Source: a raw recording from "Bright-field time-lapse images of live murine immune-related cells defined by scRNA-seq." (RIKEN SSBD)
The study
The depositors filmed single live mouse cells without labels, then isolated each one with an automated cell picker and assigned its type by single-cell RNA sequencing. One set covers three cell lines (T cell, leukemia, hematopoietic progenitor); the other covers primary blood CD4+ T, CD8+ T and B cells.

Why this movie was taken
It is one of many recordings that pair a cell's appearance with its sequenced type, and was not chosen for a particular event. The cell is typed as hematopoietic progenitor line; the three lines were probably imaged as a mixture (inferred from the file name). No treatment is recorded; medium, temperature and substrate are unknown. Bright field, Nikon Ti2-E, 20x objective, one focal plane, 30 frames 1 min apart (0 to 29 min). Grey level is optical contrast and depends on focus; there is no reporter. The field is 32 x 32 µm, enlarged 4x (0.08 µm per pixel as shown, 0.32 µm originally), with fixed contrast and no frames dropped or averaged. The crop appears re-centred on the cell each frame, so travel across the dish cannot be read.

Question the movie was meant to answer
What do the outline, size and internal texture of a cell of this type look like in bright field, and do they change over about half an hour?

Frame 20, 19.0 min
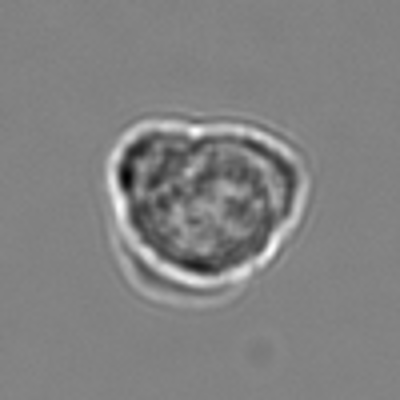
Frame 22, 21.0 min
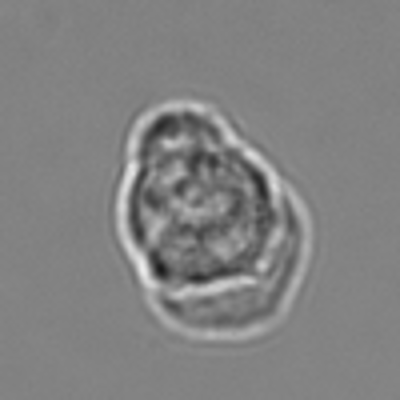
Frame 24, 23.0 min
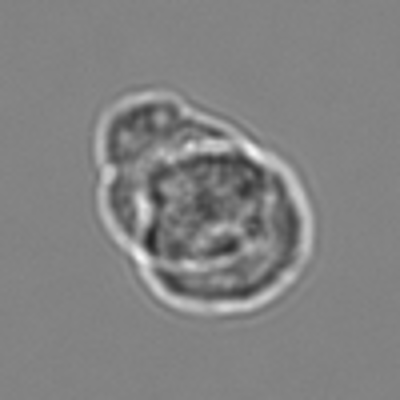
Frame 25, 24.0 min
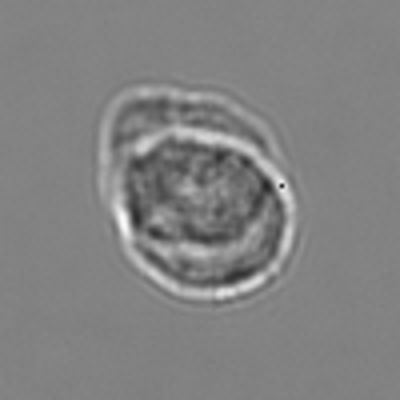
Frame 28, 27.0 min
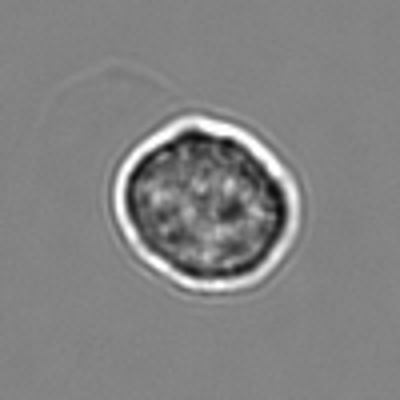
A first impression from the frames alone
The cell body appears to move into its new protrusion and vacate the old end. Seen: at 20-21 min a clear veil lies opposite a cytoplasm-filled knob. By 22-23 min the veil holds mottled material and has a strong outer margin. At 24-25 min the contour between veil and body fades, and the strong body edge now runs between the core and the former knob. The knob has by then become a pale cap, which is almost empty by 26-27 min. The thick-thin boundary therefore jumps from one side of the core to the other in about 4 min, while projected area rises by about 40% and then recovers. Inference: this looks like one step of bleb-based translocation, with cytoplasm and core flowing into the new compartment and the old one left as an emptied rear. The notes describe an exchange of ends but do not propose a step of body movement. A front-rear reversal, passive tilting or a focus change could look similar.

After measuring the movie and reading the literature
Cell's "step" is two blended exposures
In this one movie the blood-progenitor cell seems to pour itself from one end into a new protrusion, but the frames are best explained as two offset pictures of the same cell cross-fading, probably where neighbouring camera tiles were blended.

Untested first: no raw tiles, stage positions or acquisition notes are available, so the origin of the double image is inferred, and removing the second copy with one fixed shift failed.

For its first 15 minutes the cell is a single body with a blunt, cytoplasm-filled knob that swells, shrinks and shifts. From 16 to 28 min a pale arc appears opposite the knob, gains texture and a strong rim, while the knob end pales to an empty cap and vanishes. The first reader saw the body pouring into a new protrusion. This is one event in one cell; none of five other movies repeats it.

The exchange of edges is really in the frames. But at 22-24 min two nearly complete outlines cross, and the grainy core is where they overlap. Two results separate a moving cell from two superimposed pictures.

First, empty background. Averaging independent exposures lowers camera noise; blending this movie's own clean frames equally lowers it to 0.715. In the movie, noise is steady for 16 frames, falls smoothly to 0.72 at 23 min and recovers. The fall is deeper at the bottom of the crop before 23 min and deeper at the top afterwards, as if the crop passed through a blending zone.

Second, the rims. In clean frames rims on opposite sides sum to about two rim units. In all seven frames from 20 to 26 min they sum to 0.97-1.10, while their shares swap from 0.41/0.58 to 0.77/0.20 between 21 and 26 min. That is a cross-fade. At 17-19 and 27 min the sum rule fails, probably because the second rim is too close or too faint.

A shifted-copy simulation reproduces the look and the area rise. Two of five other movies show graded noise drops, along columns in a T cell and rows in another progenitor; only the T cell also shows an obvious double rim. A leukemia cell with real veils shows no noise drop, though it has a weak steady row gradient that I cannot explain.

Blending of tile overlaps is standard in time-lapse mosaics and ghosting there is known, so stitching is the likely source; the record is silent. Whether the 4-um offset is misregistration or movement between exposures is open.

Bleb-driven movement is a real proposal in the literature, but these frames give no evidence for it. Shape, area and texture of this cell from about 16 to 28 min should not be used; background noise offers a simple screen for other crops.

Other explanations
1. Bleb-based translocation (first reader). For: a cytoplasm-filled knob really comes and goes from 0 to 15 min. Against: cell movement cannot lower noise in empty background or grade it along rows, nor predict rims that sum to one. About 1-2% as cause of the exchange. The decisive biological test, motion of the core in uncropped coordinates, cannot be run here.
2. Front-rear reversal or tilting: same objections, about 1%.
3. Focus change: could lower rim contrast, but camera noise should not depend on focus and two crossing outlines are not expected. Below 1%.
4. A second cell overlapping: gives crossing outlines, but not the noise drop or reciprocal fading. Below 1%.
5. Averaging of successive time points: gives doubling and lower noise, but not a row gradient that reverses; the record says no frames were averaged in preparing this version. About 2%.
6. Smoothing by resampling or compression alone: can lower noise, not make the second outline. Possible contributor.

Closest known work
Nearest opened: PMC5504007 (MIST): time-lapse mosaics of live cell cultures from overlapping tiles; linear or non-linear blending in overlaps; stage repeatability as an error; sparse images are hard to register. Same: the proposed mechanism. Differs: the passages read do not show a cell mimicking a motility step. Left as new: only this instance and a simple noise screen; no biology.
PMC11512480 (vEMstitch, opened): "ghosting of the fusion area" when overlaps cannot be matched. Same: doubled structures. Differs: fixed EM sections.
PMC3989058 (bleb review, opened): models in which blebs move cytoplasm and the centre of mass forward. Same: the proposed biology. Differs: not needed here.
PMC6391022, PMC4328143 (abstracts only): cytoplasmic inflow into blebs; stable-bleb migration in zebrafish.

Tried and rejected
Unsharpened cepstrum: score does not separate blended from clean frames. Filtered cepstrum: 3 frames only. Inverse echo filter: always chose the smallest weight, in clean frames too; the second copy remained visible, so it counts as a failed test. Rim search with low threshold: locked onto the faint outer diffraction ring, sums not one; repeated with one fixed threshold of 9 grey levels for all frames, the version now used. The threshold was raised after seeing that failure; clean frames scored the same way give sums near 2. Repeated frames: none, smallest neighbour difference 7.7 grey levels; background level drifts only 129 to 132.

